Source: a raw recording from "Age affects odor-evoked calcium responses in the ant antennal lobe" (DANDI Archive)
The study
The authors use volumetric two-photon imaging of the antennal lobe in living clonal raider ants (Ooceraea biroi) to ask whether odour coding differs between young, nurse-like ants (about two weeks) and older, forager-like ants (about two months). Stimuli were five general odorants and two alarm pheromones, at 3% or 48% in paraffin oil, or the solvent.

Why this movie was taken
It is one of many recordings in that comparison, not chosen for its content: a 15-day-old worker given 3% ethanol. The same ant has at least one other 3% ethanol recording. GCaMP6s reports calcium in Orco-positive olfactory sensory axons in the glomeruli. Right lobe; up is lateral, right is anterior (the picture may be rotated or mirrored). Top: mean of 4 planes 25-70 µm deep; bottom: 85-130 µm. Left: fluorescence; right: dF/F against the first 3 volumes (dark grey no change, brighter a rise, black a fall). 40 volumes, 1.21 s apart, 0 to 47.18 s; odour triggered 2.4 to 7.4 s. Pixels 0.385 µm. Only 8 of 33 planes are used; glomeruli elsewhere are missed. Aligned in x and y only; depth shifts can cause flicker or mottling, and bleaching is uncorrected.

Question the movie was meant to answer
Does calcium in the glomeruli change around the ethanol stimulus, and if so where, when and in which direction?

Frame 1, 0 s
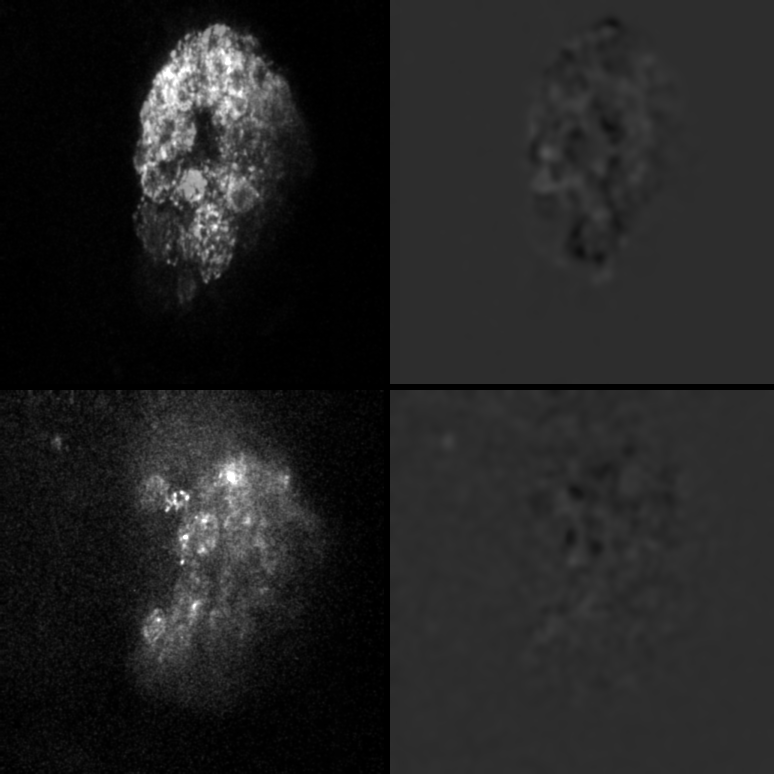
The olfactory sensory neurons are at rest here, about 2.4 s before ethanol is triggered. Their cell bodies sit in the antenna, and what is imaged is their axon terminals in the antennal lobe. From other work, each neuron typically expresses one odorant receptor with the co-receptor Orco, and axons sharing a receptor converge on the same glomerulus, where they excite projection neurons and local interneurons. Clonal raider ants have roughly 500 glomeruli. Odour binding opens the receptor-Orco channel, spikes reach the terminals, and calcium entry brightens GCaMP6s; inhibition of ongoing firing could dim it. Only this sensory input is reported, not the lobe's output.

The superficial slab shows tightly packed glomeruli, some with labelled rims and punctate terminals, around a poorly labelled core that probably holds other neurites or tracts. The deeper glomeruli look sparser and dimmer, partly because tissue scatters light. Resting brightness mixes reporter level, axon density and calcium, so a bright glomerulus is not necessarily an active one.

The dF/F mottling is weak, of both signs, and no glomerulus stands out as a whole; since this volume belongs to its own baseline, it probably reflects noise and small movements. The test is whether 3% ethanol, a general odorant, shifts calcium in particular glomeruli.

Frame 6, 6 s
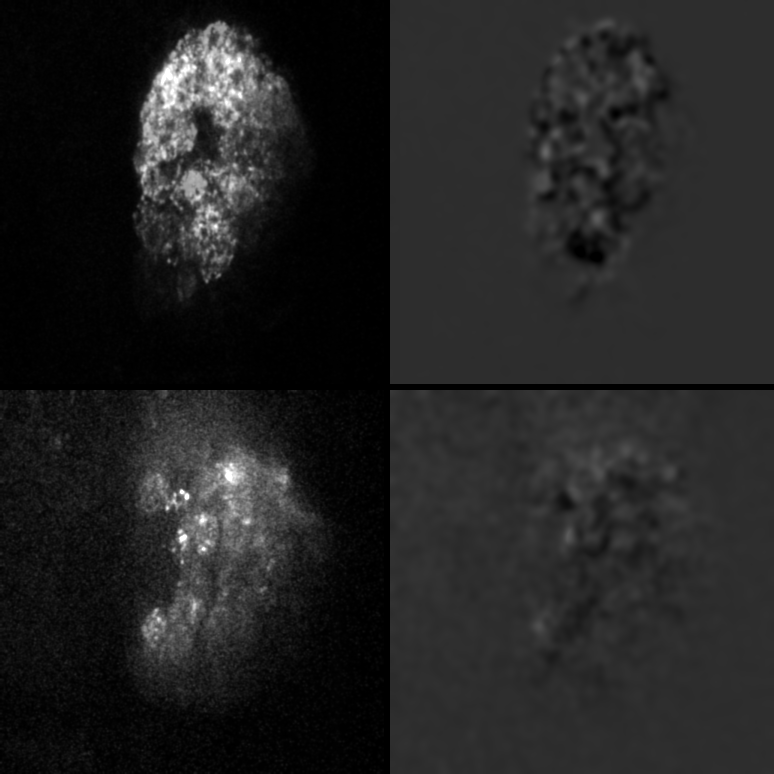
About 3.6 s after the ethanol trigger, the sensory axons show no clear odour response in these planes, although some deep terminals have gained signal. In the lateral part of the deeper slab, calcium signal stands about 27% above baseline at 5 s and about 19% now. A true weak rise is possible: this ant's other 3% ethanol recording shows a similar gain there, and its propionic acid recording only about half as much. However, the gain here also reaches diffuse signal beyond the lobe, and medial glomeruli dim at the same moment, so a tilt or depth shift fits as well. A small spot inside the well-labelled posteromedial glomerulus brightens too, beside darker terminals of the same glomerulus, which again could be displacement.

The superficial slab has stronger mottling of both signs, but comparable mottling appeared at about 1 s, before the odour. Its labelling pattern now matches the resting pattern less well, so different terminals have probably entered the planes.

The darkest patch, in the medial glomeruli, could suggest suppressed firing. However, this region was already dark at 0 s, bright at 1 s and near baseline at 5 s, which fits movement better than inhibition. Responsive axons may also lie outside these planes, or be too weakly driven at 3%.

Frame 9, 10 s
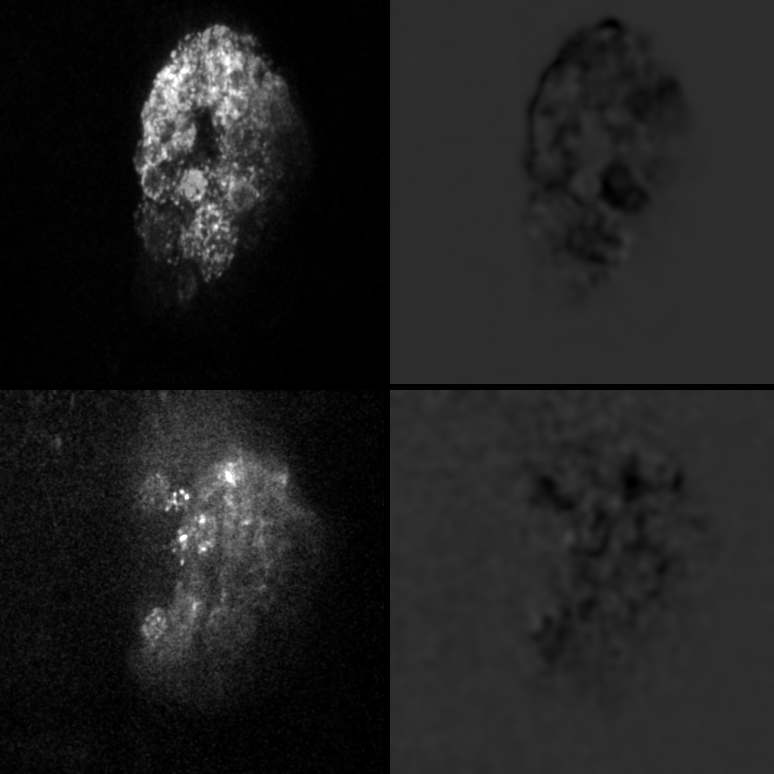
The sensory axons begin to lose calcium signal across both slabs as the odour trigger ends: the lobe is about 3% below baseline in the superficial slab at 7 s and 9% below in both by 10 s. Bleaching alone should be steepest at the start, so something else, such as a depth shift or a change in firing, probably adds to this onset.

One superficial patch dims about twice as much, by 18% at 10 s, and is the first candidate response. It lies just anterior to the bright, compact glomerulus and covers a rimmed glomerulus plus terminals between the two, so it is not clearly one receptor class. Ethanol or its withdrawal may have reduced firing, or local interneurons may have inhibited these terminals, as in flies (PMC4994068). In carpenter ant projection neurons, odour-evoked calcium decreases can bottom out about 1 s after the odour ends (PMC2841603). Yet this ant's other ethanol recording shows only a few per cent of extra dimming there, while its propionic acid recording shows a strong, later one. A shared movement or an unspecific effect is therefore more likely than inhibition by ethanol.

In the deeper slab, the lateral gain is gone by 8 s. The spot in the posteromedial glomerulus peaks at 7 s, about 38% above baseline, then fades by 10 s, while the glomerulus as a whole gains only about 7%. No glomerulus shows clear excitation.

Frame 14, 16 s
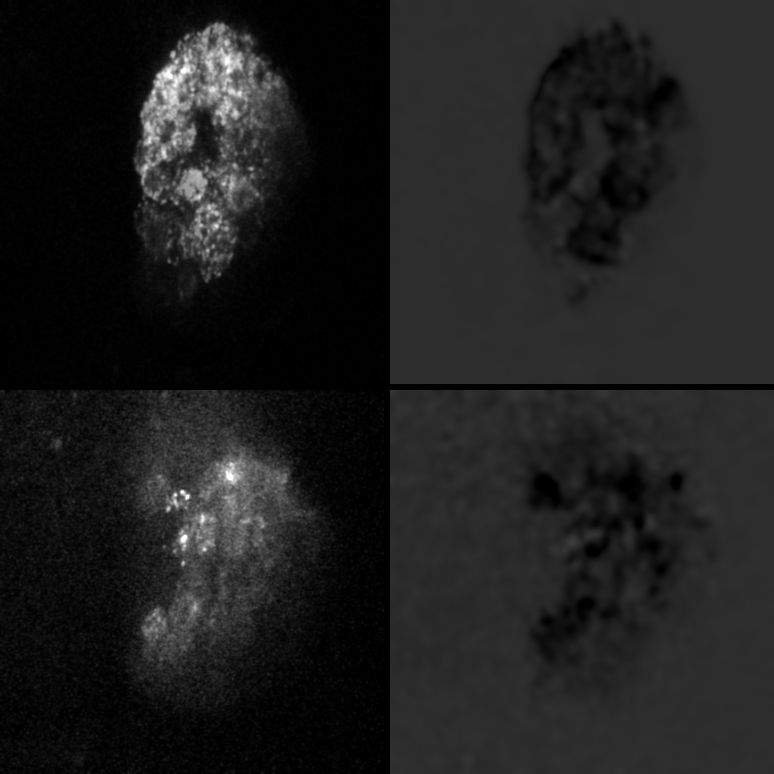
The sensory axons now show a widespread loss of calcium signal, about 14 to 16% below baseline in both slabs, with no clear excitation in any glomerulus. The fall that began near 7 s is fast until 11 s, when the superficial slab is already down about 13%, and then nearly levels off. The superficial glomeruli partly recover at 12 s and darken again by 15 to 16 s. Neither the late, fast onset nor the reversals fit bleaching alone; depth shifts probably explain much of it, although a broad drop in firing as the odour ends is not excluded.

The glomerulus anterior to the bright, compact one stays about 20% below baseline, briefly a little less at 12 s, while its neighbours catch up. It is now only about 6% dimmer than the lobe as a whole, so a glomerulus-specific inhibition is less convincing than at 10 s, though not excluded. The medial dark patch has returned, again fitting movement.

In the deeper slab, a faint glomerulus at the posterolateral edge dims more steadily, forming a compact patch from 13 s and reaching about 30% below baseline, twice the surrounding loss. Delayed, lasting suppression of its axons is possible, but so is its drift out of these planes.

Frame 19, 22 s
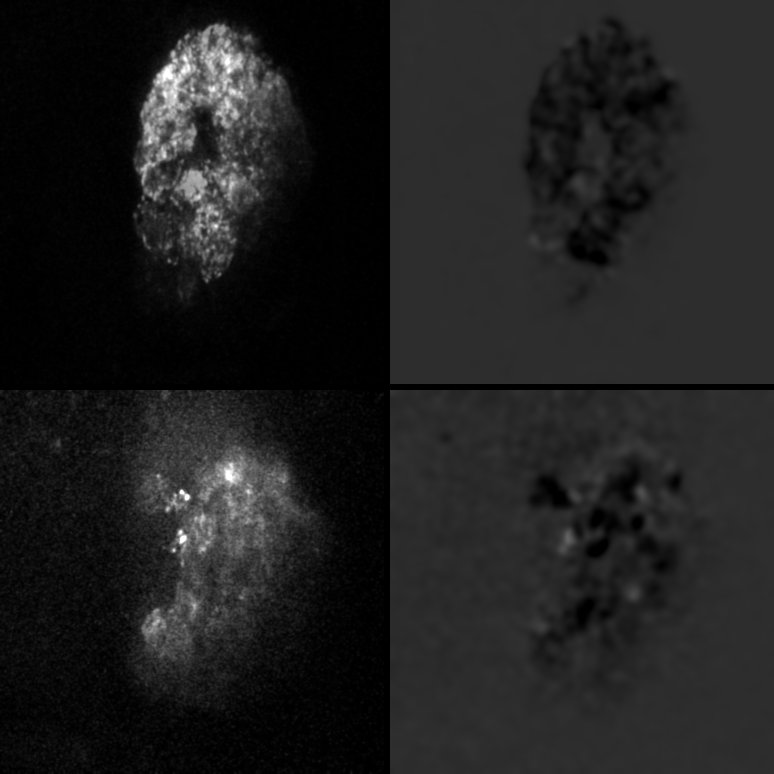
The sensory axons still show no ethanol-specific response 14 s after the trigger ended. Their widespread loss of signal has stopped growing, at about 13% in the superficial slab and 11% in the deeper one, and is patchier than at 16 s. In the deeper slab, small bright spots emerge from 18 s beside persistent dark patches. One lies along the posterior edge of a cluster of bright terminals, while the dimmer glomerulus just anterior to it fades; others appear in the posteromedial glomerulus and anteromedially. Such side-by-side gains and losses, more than 10 s after ethanol ended, suggest that terminals have shifted within the planes rather than that new axons have been excited.

The dark patch over the posterolateral glomerulus has spread toward neighbouring bright terminals, whose arrangement has also changed. This weakens my suggestion of suppression there and favours drift. In the superficial slab, a dim posteromedial glomerulus shows a sharper rim while the punctate glomeruli anterior to it turn darkest, again fitting a depth change.

The glomerulus anterior to the bright, compact one has regained part of its signal and, from about 18 to 19 s, is no dimmer than the lobe average. Its extra dimming was therefore temporary, lasting roughly 10 s. That would suit a passing inhibition, but also a passing shift in depth, so selective inhibition remains unproven.

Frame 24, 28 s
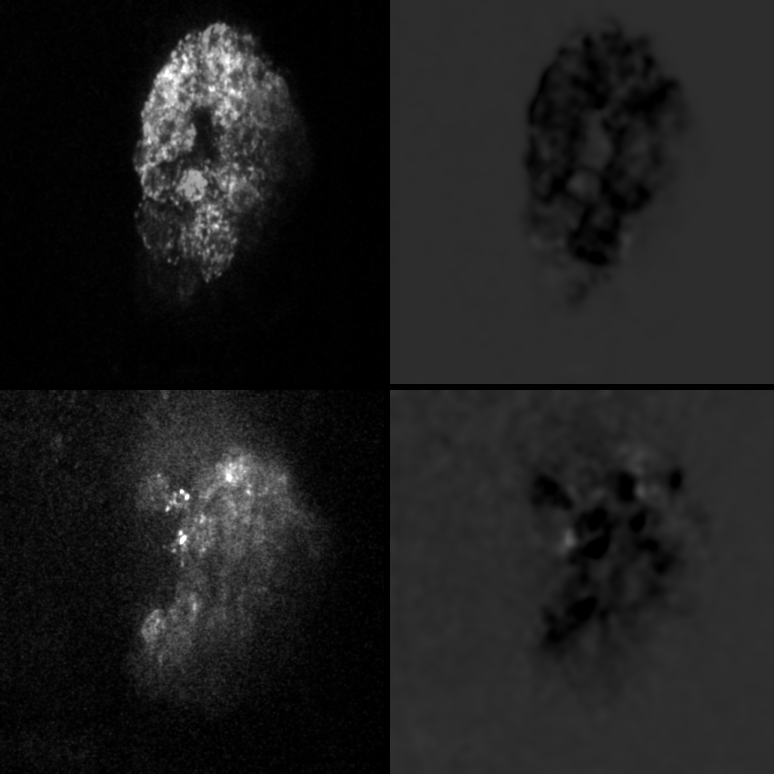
The sensory axons still show no ethanol-linked rise, and their loss of signal persists about 20 s after the trigger ended. In the deeper posteromedial glomeruli, patchy dimming joins into a stronger, continuous band by 25 s and holds to 28 s. Its anterior part was already about 20% down at 12 s and from 16 s on; what is new is that the posterior part deepens to match. Such stepwise spread, long after the odour, makes direct odour inhibition unlikely; drift of these terminals out of the planes, perhaps with bleaching, fits better.

The small bright spot behind the deep glomerulus that darkens most fades at 23 s, stays weak to 25 s and returns by 27 s, next to dark patches that barely change. This supports small displacements of strongly labelled terminals rather than renewed excitation.

In the superficial slab, the bright, compact glomerulus stays within a few per cent of baseline while the punctate neighbours lose about a quarter of their signal. This probably does not mean steadier calcium: its even brightness and unusually small flicker suggest that its signal is clipped near the detector's ceiling, so bleaching, drift or a calcium change could all be hidden there.

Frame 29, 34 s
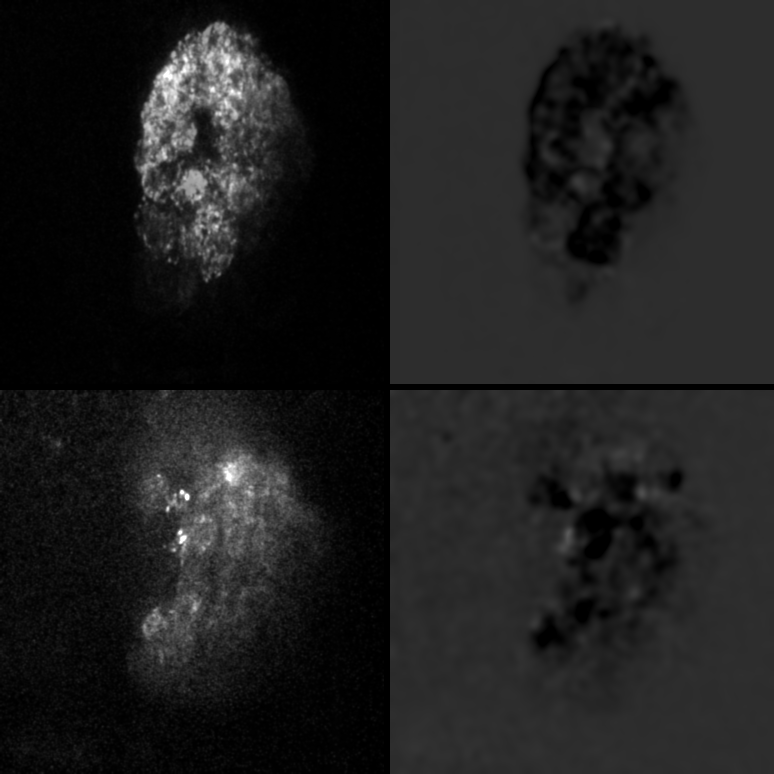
The sensory axons still show no ethanol-linked response, nearly 27 s after the trigger ended, and their loss of signal, now about 17%, lasts without a coordinated return to baseline. In the deeper posteromedial glomeruli, the continuous band of dimming from 28 s breaks up after 30 s into two smaller patches, while rounded glomerular outlines become clearer in the fluorescence by 34 s. Signal returns between the patches rather than across whole glomeruli, so the terminals there have probably moved partly back into the planes; bleaching alone would not reverse.

The small bright spot behind the darkest deep patch disappears at 29 s, is faint at 30 s, is lost again at 31 s and is back by 33 s, while that dark patch persists. This again fits displacement.

In the superficial slab, the medial punctate glomeruli hold a dense dark patch from 29 to 34 s. They had reached the same depth briefly at 23 and 25 s, so this steadies a flicker rather than starting a new response. Lower resting calcium in those axons is possible, but repeated shifts in depth explain it better. The bright, compact glomerulus still stays near baseline, which says little if its signal is clipped.

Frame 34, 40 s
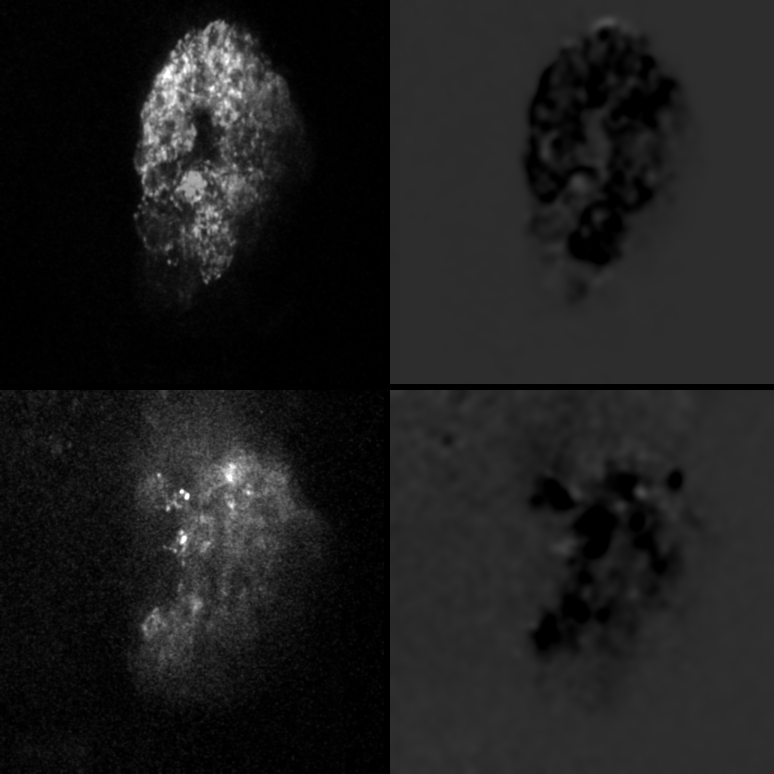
The sensory axons still show no ethanol-linked rise or recovery about 33 s after the trigger ended; calcium signal remains below baseline across both slabs. In the deeper slab, the posteromedial dimming merges at 36 to 38 s, breaks up at 39 s and thickens again at 40 s. The small bright spot behind the darkest deep patch changes in step: it is faint at 35 to 38 s, strong at 39 s and weaker at 40 s. Terminals this far apart, probably carrying different receptors, are more likely to share a movement than a common change in firing.

In the superficial slab, the dark patch over the medial punctate glomeruli loosens at 36 to 38 s and returns by 39 s, weakening my 34 s suggestion of lower resting calcium there. A thin bright rim also appears at the lobe's lateral tip, above darker terminals, which fits tissue displacement.

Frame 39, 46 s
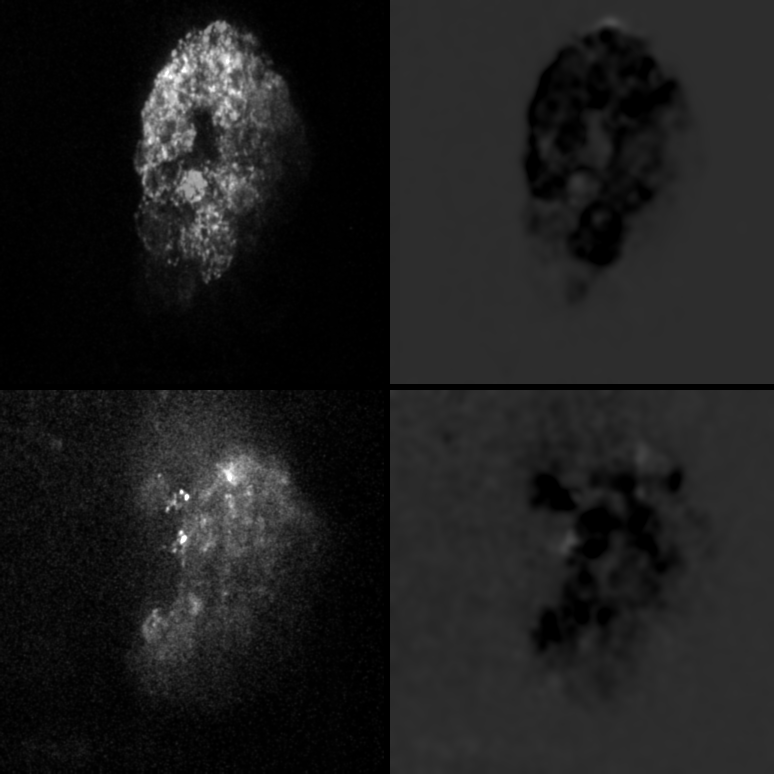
The sensory axons end the recording with calcium signal below baseline in both slabs, by about 20%, and no ethanol-linked rise or recovery about 39 s after the trigger ended. The medial punctate glomeruli again regain signal at 41 to 42 s and lose it by 44 to 46 s, while the bright rim at the lateral tip fades and returns. In the deeper slab, the small bright spot behind the darkest patch strengthens at 46 s, and a faint gain appears near the lateral edge as one among the anterolateral dark patches weakens. Such repeated, paired reversals fit shifting terminals better than changing firing.

Across these planes, then, I find no convincing excitation to 3% ethanol. Two early changes remain weak candidates: the brief lateral gain in the deeper slab at 5 to 6 s and the temporary dimming anterior to the bright, compact glomerulus, clearest against the rest of the lobe at 10 s. This ant's other ethanol recording shows a similar lateral gain but not that dimming, which appears instead with propionic acid, so it is not specific to ethanol. That other recording also shows a deep glomerulus rising by about 30% during the odour; here the same region stays flat. Responsive glomeruli may lie in unsampled planes, or the drive at 3% may be weak and variable.

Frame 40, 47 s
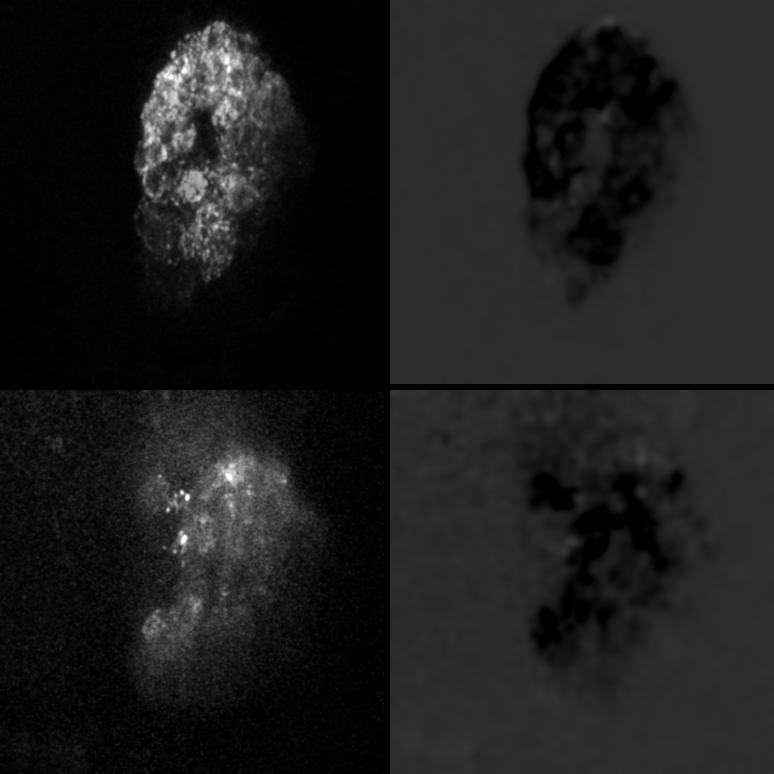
The sensory axons do not visibly change state in this last volume, about 40 s after the ethanol trigger ended: signal stays below baseline in both slabs, with no late excitation or coordinated recovery. In the deeper slab, the small bright spot behind the darkest patch and the faint gain near the lateral edge both weaken within one volume, while the dark patches around them barely change. In the superficial slab, the bright rim at the lateral tip fades and the patch over the medial punctate glomeruli loosens, as the posterior glomeruli stay dark. These brief reversals are no larger than earlier flicker and again fit small tissue shifts.

GCaMP6s usually recovers within seconds once calcium returns to rest, so the reporter's own kinetics cannot explain such a lasting loss. Drift and bleaching probably account for most of it, though a slow fall in resting calcium cannot be excluded. The conclusion at 46 s stands.

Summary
Odours excite or inhibit sensory neurons in the antenna, whose axons carry that activity to glomeruli in the antennal lobe. From other work, axons expressing the same odorant receptor converge on the same glomerulus. GCaMP6s reports calcium in these terminals, not the lobe's output. At 0 s the axons were at rest, with weak mottling of both signs in dF/F. During the ethanol trigger (2.4 to 7.4 s) no glomerulus clearly brightened as a unit, but lateral terminals in the deeper slab gained about 27% at 5 s and were back to baseline by 8 s, and a spot in a posteromedial glomerulus peaked at 7 s. From about 7 s the whole lobe lost signal, reaching about 13% below baseline by 11 s in both slabs and 20% or more by the end. A superficial patch just anterior to the bright, compact glomerulus dimmed ahead of it, by 18% against 9% at 10 s, but matched the lobe again by 19 s. Deeper glomeruli formed dark patches that merged and broke up until 47 s, without coordinated recovery. Side-by-side gains and losses, and a deep labelling pattern that drifts steadily away from its starting one, point mainly to depth drift, probably with bleaching.

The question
The movie answers the question only partly. In these planes I saw no convincing calcium rise to 3% ethanol. The brief lateral gain at 5 to 6 s is a weak candidate: it recurs in this ant's other ethanol recording, and about half as strongly with propionic acid, but here it also reaches diffuse signal outside the lobe. The candidate decrease, anterior to the compact glomerulus from 7 to 18 s, does not recur with ethanol and does appear, later, with propionic acid, so it is not ethanol-specific. The later, widespread decrease (28, 40 and 47 s) is too patchy and lasting to assign to ethanol, and this ant's other recordings also dim. Weak responses could be hidden by movement, glomeruli in the 25 unused planes were not tested, and no solvent recording was compared, so this is not evidence that the ant cannot detect ethanol.

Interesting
First, the lobe-wide loss starts late, near the end of the trigger, whereas bleaching should be fastest at the start. This ant's other ethanol recording and its propionic acid recording also fall after about 5 to 7 s. The brain may shift around the odour pulse, or many axons may reduce firing when it ends. My confidence in the timing is good, in the cause low; solvent trials with depth registration and a calcium-insensitive red label would separate these.

Second, the bright, compact glomerulus seems steady, but probably because its signal is clipped: it sits at the same level in three recordings of this ant and flickers about half as much as equally bright terminals. I am fairly sure of this. Its calcium is in effect unmeasured here; imaging at lower detector gain would show whether it responds.

Third, in this ant's other ethanol recording a deep glomerulus rises by about 30% from around 4 s and fades over some ten seconds, while the same region stays flat here. Its axons may respond variably to a weak odour, or the glomerulus may have moved into the planes only in that trial. My confidence is low; repeated trials using all 33 planes would test it.

